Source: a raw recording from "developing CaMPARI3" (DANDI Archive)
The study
CaMPARI is a fluorescent calcium sensor that violet light converts permanently from green to red while calcium is high. Its fluorescence also dims reversibly when it binds calcium, the opposite sign to GCaMP. The authors expressed CaMPARI1 and candidate variants in mice with viral vectors and compared them by two-photon imaging of living visual cortex.

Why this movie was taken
It is one of many recordings made to compare variants. Mouse phpV14-1 (P60, sex unknown) received CaMPARI1 variant 14 by retro-orbital PHP.N-capsid virus. Imaging was at 950 nm, 70 µm deep by the recording's name, during visual stimulation whose type and timing are not stored; no violet-light time is given. Left: fluorescence, fixed contrast. Right: same area, fall below each pixel's 85th percentile in noise units, so dimming is white. The clip runs 0 to 59.6 s in 150 frames, 12 raw frames averaged each (about 0.4 s), smoothed in time and space. It is a 172x172 px crop of a 512x512 field, placed to include the clearest local dip in the authors' traces, so not a random sample. No scale. Motion and bleaching are uncorrected; faint flickering mottle is noise, and movement, bleaching, stray light or vessel shadows can also show.

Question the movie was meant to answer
Does the fluorescence of this variant change during the recording, and if so where, when and how reversibly?

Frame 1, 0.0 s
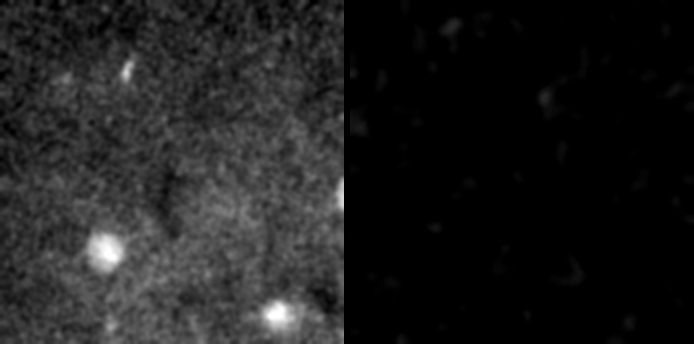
This is the superficial visual cortex of a living mouse, where sparse cell bodies sit among a dense felt of dendrites and axons, the neuropil. The virus reached the brain through the blood, and the cells that took it up make CaMPARI1 variant 14, a circularly permuted Eos protein joined to calmodulin and its target peptide. When a neuron fires, calcium enters through voltage-gated channels, calmodulin wraps the peptide, and the chromophore becomes less fluorescent. Pumps and exchangers then clear the calcium, and the green signal should return. No violet pulse is recorded, so this reversible dimming, rather than photoconversion, is what the movie can test while visual stimulation may be driving the cells.

Two compact, strongly labelled profiles, probably somata, stand out, with part of a third at the edge. A short bright process lies farther away, and diffuse labelling between them fits neuropil. The dark streak through this neuropil is probably a vessel, whose blood carries no sensor.

At the start, the sensor is mostly near its own bright level: the dimming map is almost empty, with no coherent fall in either bright soma. The faint arc in the neuropil is close to noise, so calcium appears low, though silence cannot be proved.

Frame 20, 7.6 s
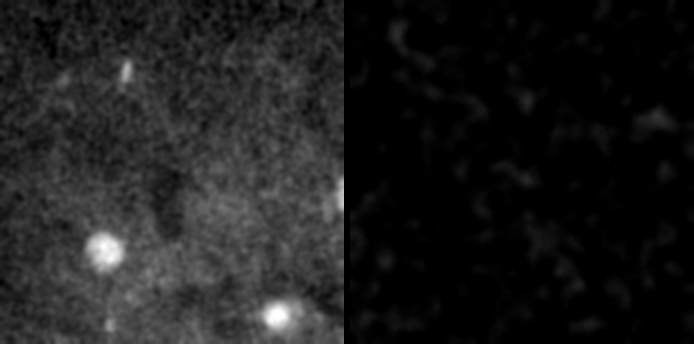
The two labelled somata stay within a few percent of their bright level through these 7.6 s, so most of the variant in them probably remains calcium-free, with no sustained calcium load. The second soma, the one away from the dark gap, shows the clearest early dip: it is about 3 to 4% down at 0.8 to 1.2 s, then comes back over several seconds. The soma beside the dark gap falls about 4% from its opening level over the same second but barely registers as dimming, and recovers by about 5 s. A few spikes in both cells could do this, but so could a slight shift of bright cells, and the neuropil dips a little at the same moment, so the dip is too weak and too shared to call a response.

By 7.6 s the neuropil carries slightly more scattered dimming, in patches that match no cell or dendrite and spare both somata. Synchronous synaptic input can raise calcium in many fine processes at once. Here, noise or a small change of focus is at least as likely, because the bright process changes length between moments. The probable vessel does not measurably widen, so nothing suggests dilation. Low calcium, or activity too brief or too small for this sensor to report, would both fit.

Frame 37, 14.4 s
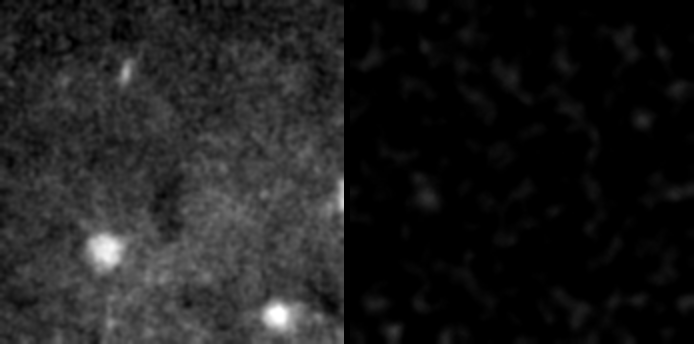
The neurons still give no clear calcium response. Both labelled somata hold their brightness within about 3% of their mean and the dimming map stays nearly empty over them, so neither shows the sustained calcium rise that a strong, lasting spike train should produce.

The neuropil's scattered dimming at 7.6 s has gone by 8.8 s. It returns weakly at 11.2 s, is nearly absent at 12.0 and 13.2 s, and reappears at 14.4 s in mostly different patches, including one some distance from the soma beside the dark gap. An active dendrite or local group of axons should dim repeatedly in the same place, so small focus shifts or noise across the field explain this better. In the last 0.8 s both somata and the neuropil slip by about 2% together, which again points to a shared cause. Weak, shared synaptic calcium remains possible.

The neuropil recovered from each dip before this last one, so lasting sensor loss through photoconversion or bleaching is not evident so far.

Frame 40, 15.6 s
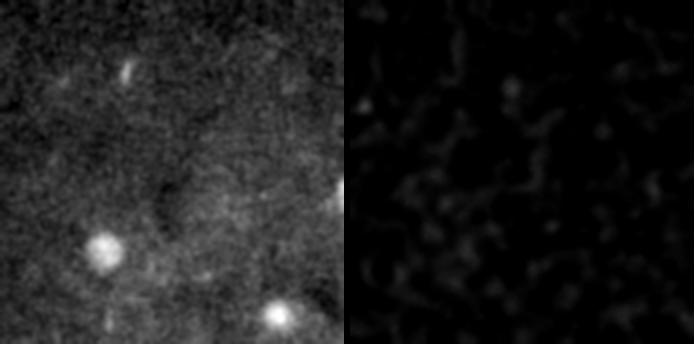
The whole field loses signal together and has only begun to recover by 15.6 s, with no convincing calcium response in either labelled neuron. Neuropil dimming thickens at 14.8 and 15.2 s, when the felt is about 3% below its level at 13.6 s, then thins into separate patches. A calcium wave should travel from a source, and an active dendrite should dim along its length, but neither pattern appears.

Both somata fall by about 5% over the same 1.6 s and reach their low together at 15.2 s. By 15.6 s the second soma has turned back a little sooner than the soma beside the dark gap, which still carries faint patches of dimming. A few spikes could lower the sensor signal this little, as calcium-bound calmodulin grips its peptide. A field-wide brightness change or slight focus shift is more likely, since two cells and the neuropil fall in step and the somata fall no further than the shared change predicts. Shared synaptic input remains possible, but without stimulus times it cannot be tied to vision.

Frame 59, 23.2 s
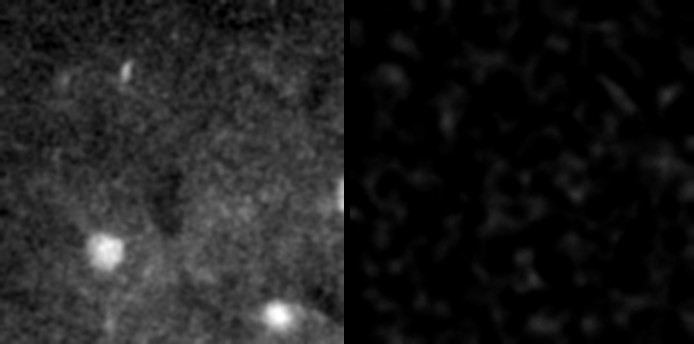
The labelled neurons first recover fully, then begin to lose signal again together with the neuropil. The second soma is back at its bright level by about 16.4 s and the soma beside the dark gap by about 17.6 s; the latter is at its brightest so far near 21.6 s. Such a small, reversible loss would suit brief calcium binding and clearance, but the neuropil dimming faded with it, so a shared change in focus or brightness remains the better reading. The recovery argues against bleaching or photoconversion as the cause of that dip.

The neuropil stays close to its own bright level from 16.8 to 22.0 s, then dims weakly and broadly by 23.2 s. The somata barely show in the dimming map because they start from so bright a level, yet each drops about 3 to 4% between 21.6 and 23.2 s. Calcium entering both neurons and the felt through shared input could do this, but a common slip of focus or brightness explains the equal timing more simply. One short, straight patch of dimming far from the somata could be a dendrite segment taking up calcium, but it is faint and seen only once. Whether this newest loss reverses is not yet shown.

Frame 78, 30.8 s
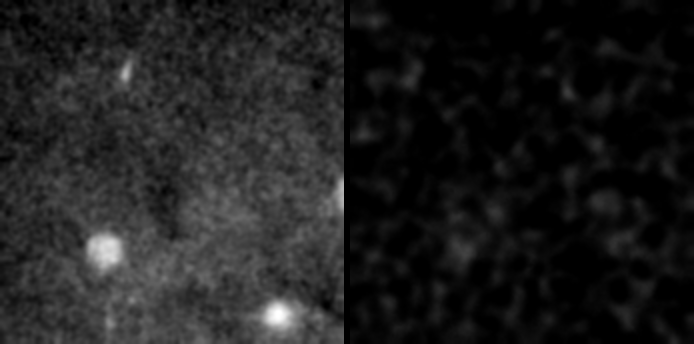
Both labelled neurons and the neuropil step down together and do not regain their earlier brightness, a change too shared to read as firing in one cell. The fall that was under way at 23.2 s reaches its first low near 25.2 to 25.6 s: the soma beside the dark gap is then about 5% below its early mean, the second soma about 4% and the neuropil about 3%. All three dip again together near 27.6 to 28.4 s and recover only in part by 29.6 to 30.0 s. A sustained rise in resting calcium across the tissue could hold some sensor in its calmodulin-bound, dimmer state, but a focus shift, a field-wide brightness change or more light-absorbing blood overhead would act on everything in this way too.

At 30.4 to 30.8 s the soma beside the dark gap dims a little more while its neighbour holds. This difference of about 2% is the only hint of activity in one neuron, and is hardly larger than the usual scatter between the two cells. The straight patch seen at 23.2 s does not recur in place, weakening its reading as an active dendrite. Part of the loss since 22 s has now lasted 8 s, so slow loss of sensor signal can no longer be set aside.

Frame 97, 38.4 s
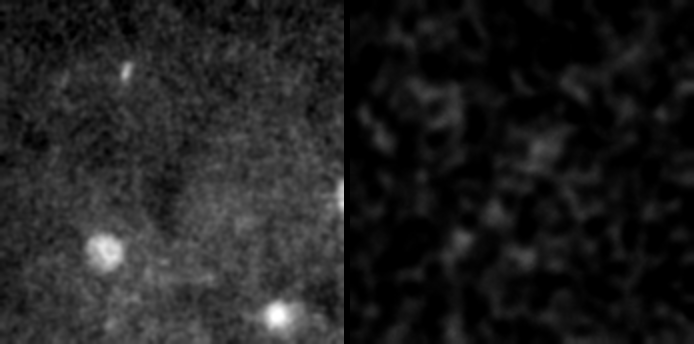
The soma beside the dark gap keeps a weak, patchy loss of sensor signal, seen over it or at its edge at most moments from 30.8 to 38.4 s. That persistence is what slowly cleared calcium, holding part of the variant in its calmodulin-bound, dimmer state, would give. Near 31 to 32 s this soma sits about 3% lower than its neighbour, which is a small excess; by 33.2 s the order has reversed, with the second soma lower. Such a swap fits small movements of either cell better than a lasting load in one. By 38.4 s the loss is a small spot on one side of the soma, where the interior looks uneven. Calcium from firing should spread through a whole soma within a second, so a slight shift of the cell or focal plane, or slow bleaching, fits better.

The second soma dims at 32.8 to 33.2 s, recovers by 34.4 s and dims a little again near 36.4 s. The neuropil stays about 3% below its level of the first 22 s throughout, so the earlier step down has not reversed. It has a stronger patch at 38.4 s that was absent just before. Local synaptic calcium could cause it, but one sighting proves nothing.

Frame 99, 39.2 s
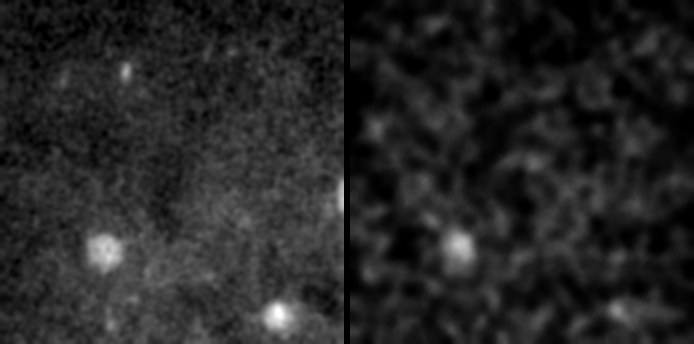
The soma beside the dark gap now gives the movie's best candidate calcium response. Its dimming grows from the small spot at 38.4 s to most of the cell body by 38.8 s, then deepens until it clearly exceeds the neuropil at 39.2 s, while the soma itself looks duller. A burst of spikes could do this: calcium enters through voltage-gated channels, spreads through the cytoplasm, and shifts much of the variant into its calmodulin-bound, dimmer state. The 38.4 s spot, which I read as a slight shift or bleaching, may have been the start of this fall, though temporal smoothing blurs the onset.

Bleaching is unlikely to act this fast in one cell. Movement remains possible, because the neuropil dims weakly and broadly too, and the second soma dims at its edge and beside it rather than across its body. Recovery over the next seconds would support calcium clearance, but refocusing could also restore the signal.

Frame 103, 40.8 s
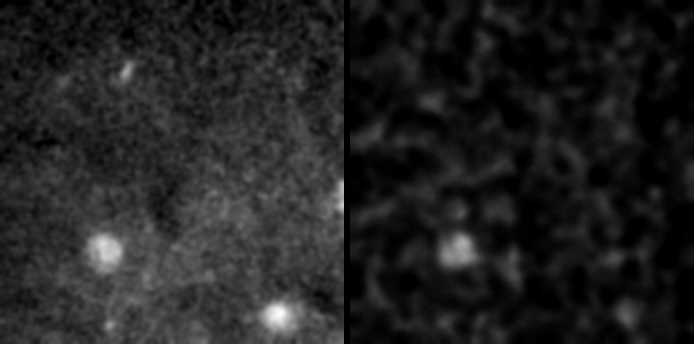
The neuron beside the dark gap probably still holds a calcium load that has begun to fall. Its sensor signal is lowest at 39.6 to 40.0 s, about 9% below its level at 38 s, then regains roughly a sixth of that by 40.8 s, with dimming still covering the cell body. A fast fall followed by a slower return is what a spike burst should give: channels admit calcium quickly, then pumps and exchangers clear it while calmodulin gradually releases its peptide. The purified parent sensor, CaMPARI1, lets go of calcium at about 0.3 per second (PMC6202339), so a return over seconds is expected, though this variant's rate is unknown. Smoothing blurs both rates.

The second soma loses about half as much, mostly around its rim, and has regained over a third of it by 40.8 s; the neuropil has regained about half of its 2% loss. The loss in the first neuron thus exceeds and outlasts the shared change, which strengthens the calcium reading over a field-wide brightness change. Local movement is not excluded, because the distant bright process also reaches its dimmest so far at 40.0 s and the soma's interior looks different. A faint patch next to the soma persists from 40.0 s and could be a dendrite, but no continuous process links them.

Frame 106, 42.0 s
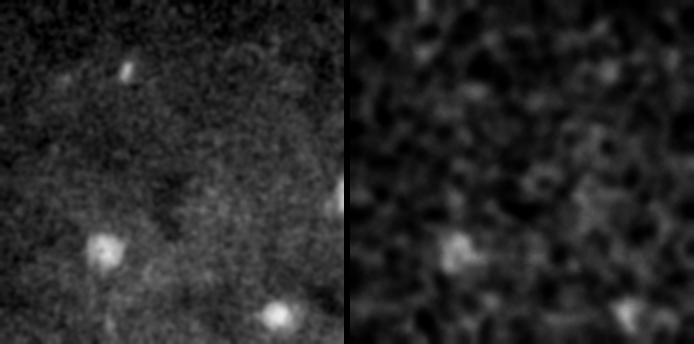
The neuron beside the dark gap has not yet cleared its presumed calcium load. Its sensor loss keeps shrinking through 41.2 and 41.6 s, then stops shrinking and strengthens slightly by 42.0 s, still over much of the cell body. Slow release of calcium by calmodulin, or a few further spikes, could delay the return.

The late uptick is poor evidence for new firing, however, because neuropil dimming spreads across the field over the same 0.8 s and the second soma also dims, with the loss now over its body as well as beside it. Synaptic drive could raise calcium in both neurons and their surrounding processes, but a shared focus shift or brightness change is simpler. The first soma's dimming also becomes uneven as its interior and outline change, which fits movement. The steep fall near 39 s remains the better candidate response; its reversibility is only partly shown.

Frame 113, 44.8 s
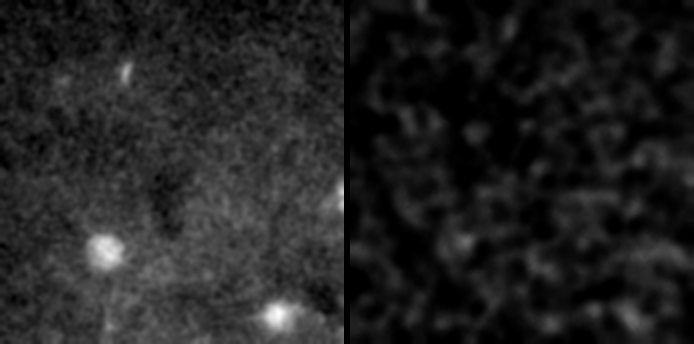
The neuron beside the dark gap has now regained much of its sensor signal, as expected if it pumped out its calcium load and calmodulin released the peptide. Its dimming weakens from 42.4 to 43.2 s, rises slightly at 44.0 s, then shrinks to a faint spot by 44.8 s while the soma looks brighter. By then about two thirds of the fall since 38 s has been undone, some 5 s after the trough and much more slowly than the fall. This supplies most of the reversibility missing at 42.0 s and argues against bleaching or photoconversion as the main cause.

The second soma's dimming peaks at 42.4 s, about 3 s after the first cell's, when it is about 8% below its level at 38 s and both cells are dimmed alike. A later calcium rise in that cell is possible. However, the distant bright process is at its brightest of the recording so far at this same moment, which a shift of focus explains better. From 42.4 s onward the two somata rise, pause at 44.0 s and rise again in step, and the neuropil brightens with them. The second half of the first neuron's recovery is therefore shared, so the full 5 s cannot be read as its calcium clearance time. The late uptick at 42.0 s did not develop into a second response.

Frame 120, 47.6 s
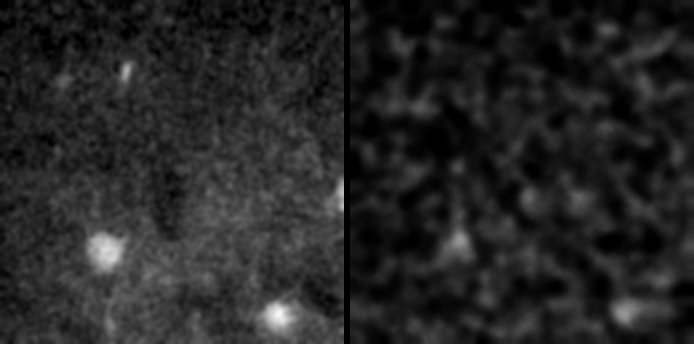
The neuron beside the dark gap does not settle fully at its bright level. Its sensor signal is nearly restored at 45.2 s, then weak dimming returns over the cell body from 45.6 s and persists to 47.6 s, far short of the fall near 39 s. A little calcium from a few spikes could hold some of the variant in its dimmer state. By 47.6 s the dimming tapers into a thin line beyond the soma, as calcium in a soma and its main dendrite might, but no labelled dendrite is visible there, so an edge shift is as likely.

The second soma recovers by about 45.6 s and dims again only at 47.6 s, while neuropil dimming also thickens, which favours a shared cause. One small neuropil spot between the somata strengthens to 46.4 s and fades by 47.2 s. This could be local calcium in a process, although smoothing can also make noise last this long. Neither soma shows a second convincing response.

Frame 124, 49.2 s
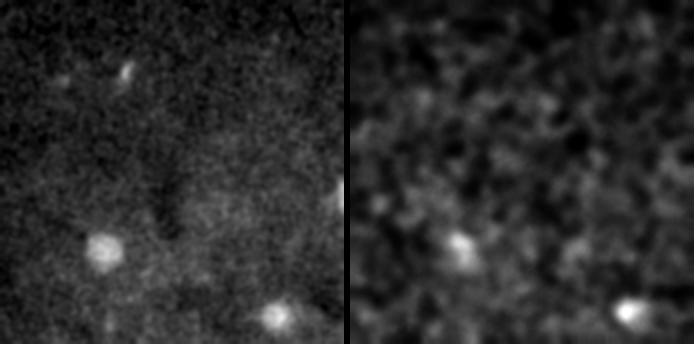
Both labelled neurons lose sensor signal together, which could be a shared calcium rise but looks more like movement. The fall comes in two steps that the cells share: a first to 48.0 s, a pause until 48.8 s, and a second by 49.2 s, when the second soma's dimming is its strongest so far and the cell itself looks duller. The soma beside the dark gap follows the same steps, slightly less deeply in the first, and the neuropil dims with both. Common synaptic drive could make both fire, admitting calcium that shifts part of the variant into its dimmer form.

However, the loss is lopsided: in each cell it is strongest on the same-facing side, and both somata sit slightly over in the opposite direction. Calcium should even out across a soma within a second, so a small tissue shift fits better. Neuropil dimming also broadens and the process near the first soma fades, suggesting some focus change.

The thin line seen at 47.6 s is gone by 48.4 s, weakening its reading as a dendrite.

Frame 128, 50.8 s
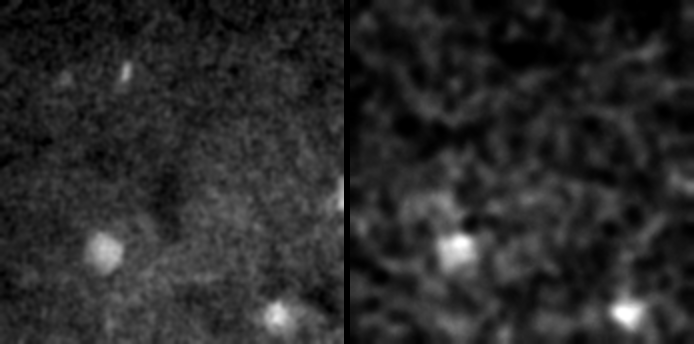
Both labelled neurons reach a deep loss of sensor signal together, so a calcium load in one cell is not what stands out. By 50.8 s the soma beside the dark gap has lost about 7% and the second soma about 8% since 46.4 s. In the first, the loss spreads from one edge at 49.2 s over most of the cell body by 50.0 s, then deepens slightly to 50.8 s while the soma looks duller and more even. If channels in both cells admitted calcium during spike bursts, diffusion would fill each soma and put much of the variant into its calmodulin-bound, dimmer state. The slow rise and plateau would then suggest continued firing, or clearance that only balances entry.

The second soma's loss is now nearer the cell's centre, so the lopsidedness at 49.2 s that favoured movement has weakened. The neuropil turns back first, from about 49.6 s, while both somata stay dim, which argues against a purely uniform brightness change. A shared input could drive both cells, but a focus shift would also dim compact bright bodies most, and the equal depth and timing in two separate cells leave the cause open.

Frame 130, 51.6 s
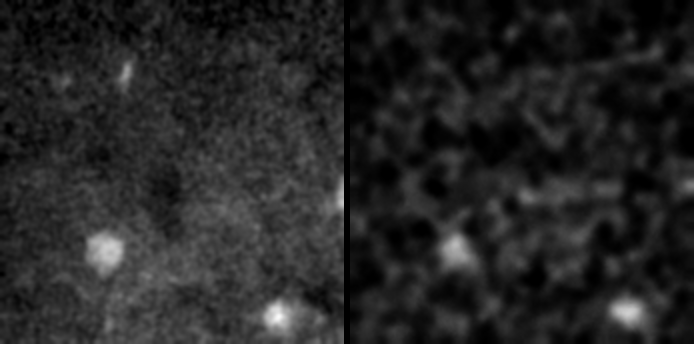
Both labelled neurons are regaining sensor signal by similar amounts, as expected if calcium entry has slowed and pumps and exchangers are now lowering the load. From 50.8 to 51.6 s the soma beside the dark gap brightens by about 3% and its dimming narrows; the second soma brightens by about 2.5% and stays clearly dimmed. The plateau at 50.8 s was therefore brief, so continued firing is not needed to explain it.

Two separate neurons turning back at the same moment and at nearly the same rate would need a shared input that stopped abruptly. The neuropil brightens with them by about 1%, so a common change of focus or brightness explains the return more simply, and neither cell gives a time course of its own.

A thin, straight line of weak dimming far from the somata lasts from 51.2 to 51.6 s, and may have begun at 50.8 s. An active dendrite or axon could produce it, but no labelled process is visible there, and smoothing can prolong noise.

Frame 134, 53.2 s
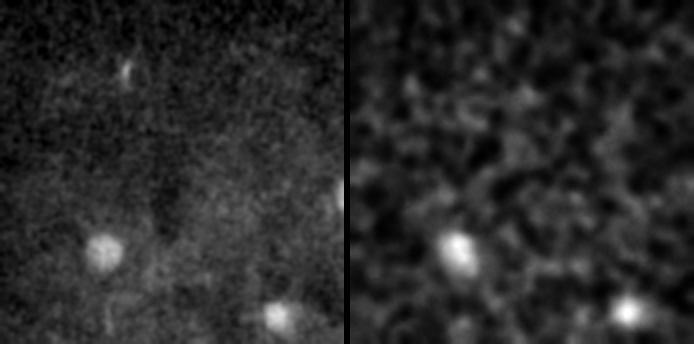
Both labelled neurons lose sensor signal again, so the recovery at 51.6 s was only a brief pause. The soma beside the dark gap is least dimmed near 52.0 s, then loses about 4% over 1.2 s, with dimming over most of the cell body by 53.2 s. The second soma follows closely but loses only about half as much, with its loss now centred on the cell, and both look duller.

New spike bursts could do this: calcium entering before the last load was cleared would put more of the variant back into its calmodulin-bound, dimmer state. Shared input could time both cells together.

However, neuropil dimming also thickens and the distant bright process fades, so a focus shift or field-wide brightness change probably contributes. The stronger loss in the somata does not settle this, because bright cells register a given fractional fall more clearly above noise. The fall near 39 s, when one soma departed from the shared change, remains better evidence of activity. The straight line of dimming has gone by 52.4 s, so it gives no lasting support for an active process.

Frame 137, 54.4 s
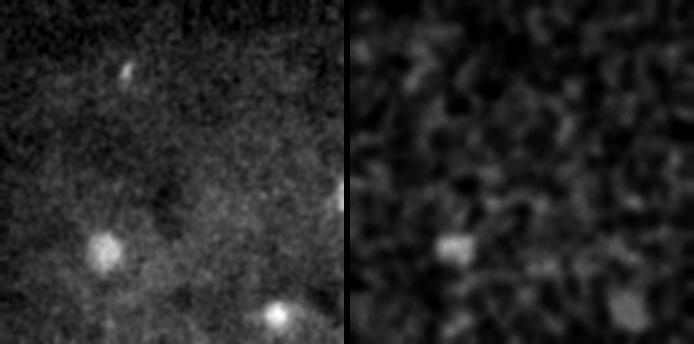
Both labelled neurons regain sensor signal, as they would if pumps cleared calcium and calmodulin released its peptide. The second soma leads: its loss eases at 53.6 s, drops by 54.0 s and is faint at 54.4 s, when the cell looks clearly brighter. The soma beside the dark gap lags, and its remaining loss shrinks to one half of the cell body.

At 51.6 s the two cells turned back equally, so a fixed difference in calcium clearance does not explain the lag. The second soma regains about half of its loss since 46.8 s within 1.2 s. The purified parent sensor, CaMPARI1, releases calcium at about 0.3 per second (PMC6202339), which would return about a third in that time even if the load ended at once. The variant in a warm brain may well be faster, but with one half of the first soma still dim and neuropil dimming thinning too, refocusing or a small tissue shift is at least as likely.

A bent neuropil patch between the somata strengthens at 53.6 s and fades by 54.4 s. It could be local calcium, but no labelled process marks it. Either way, this newest loss is partly reversible, so it is not mainly photoconversion.

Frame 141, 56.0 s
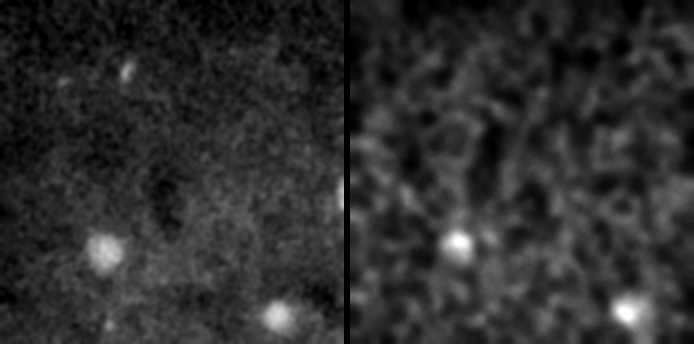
Both labelled neurons lose sensor signal again, so the recovery at 54.4 s was another pause. The soma beside the dark gap never fully recovers: its dimming is weakest near 54.8 s, builds slowly, then strengthens by 56.0 s, a loss of about 3%. The second soma returns by 55.2 s to about its level of 46 s, still below its brightness early in the recording, then falls more than 6% within 0.8 s, its loss centred on the cell as it turns duller. New spike bursts could admit calcium and return much of the variant to its calmodulin-bound, dimmer state, with shared input timing both cells. This time the second neuron would be the more active one.

However, the neuropil makes one of its largest falls of the recording so far over the same 0.8 s, about 2%, a thin process appears near the distant bright one from 55.2 s, and another below the first soma is clearer by 56.0 s. Processes coming into view as the somata dim suggest that the focal plane is shifting. This repeated, joint loss therefore remains weaker evidence of firing than the fall near 39 s, when the first soma lost about twice as much as its neighbour.

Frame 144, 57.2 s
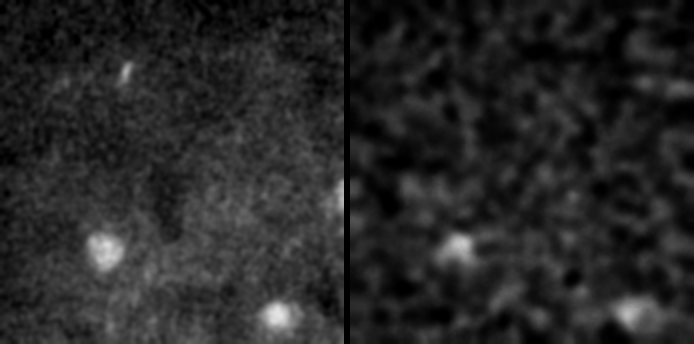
Both labelled neurons are regaining sensor signal, as expected if pumps and exchangers are lowering calcium and calmodulin is releasing its peptide. Both dim slightly further to 56.4 s, where the second soma reaches its lowest signal so far. Then both turn back over 0.8 s: the second soma regains about 4% and the soma beside the dark gap about 2%, so neither has fully recovered and the first is still clearly dimmed.

The shared timing could mean that one input drove both cells and then stopped. However, the neuropil recovers with them, its broad dimming largely gone by 57.2 s, and the thin process below the first soma, which had sharpened as the somata dimmed, now fades. That reversal supports the focal shift suggested at 56.0 s. The first soma's remaining loss is an uneven arch rather than an even fill, and its interior looks mottled, which also suits refocusing better than lingering calcium. The return again argues against photoconversion or bleaching as the main cause of this dip.

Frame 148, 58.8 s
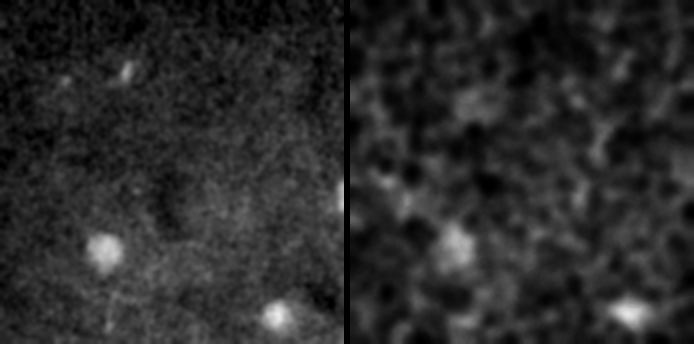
Both labelled neurons finish one recovery and lose sensor signal again. Their dimming is weakest near 58.0 s, when calmodulin in part of the sensor may have released its peptide, though both cells stay 6 to 8% below their early brightness. It then returns within about 0.8 s, covering much of the soma beside the dark gap and, more strongly, the centre of the second soma.

The joint losses near 50.8, 53.2, 56.4 and now 58.8 s come roughly every 2.5 to 3 s. Repeated visual drive could time calcium entry this way, but stimulus times are missing, and a slow rhythmic tissue movement or brightness change would give the same pattern. A shared physical cause is favoured because the neuropil dims broadly by 58.8 s in step with both cells, as it did at the earlier losses. The fine processes nearby change too little this time to show which way the focus moved.

A thin bent line of neuropil dimming at 58.0 to 58.4 s breaks up by 58.8 s, so it is weak evidence for an active process. This last loss's reversibility is not yet shown.

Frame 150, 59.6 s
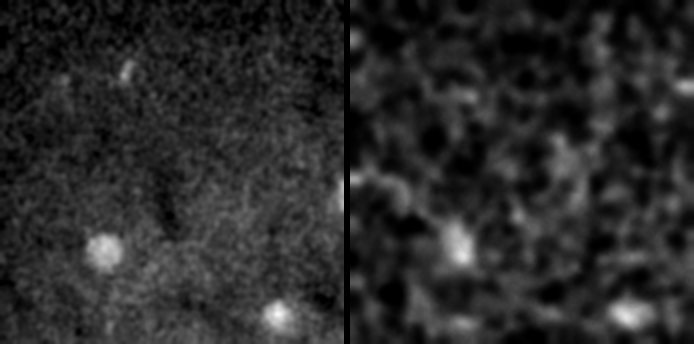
Both labelled neurons still lack part of their sensor signal when the clip ends, so this last loss is not shown to reverse. In the soma beside the dark gap, the loss narrows from much of the cell body at 58.8 s to a stronger strip along the gap-facing side by 59.6 s. Calcium should even out across a soma in this time, so a one-sided loss suits a tissue shift better than firing, and the process below it fades again. The second soma stays dimmed, easing only slightly.

A thin line of neuropil dimming runs toward the first soma and becomes more continuous by 59.6 s. It could be a dendrite of that neuron taking up calcium, but no labelled process marks it.

Overall, the variant shows brief dips that mostly reverse, on top of a loss that does not: at the end both somata are about 11% and the neuropil about 6% below their means over the first 24 s. The fall near 39 s, with its partial return over 5 s, remains the best calcium candidate; the later joint losses probably mix activity, if any, with movement.

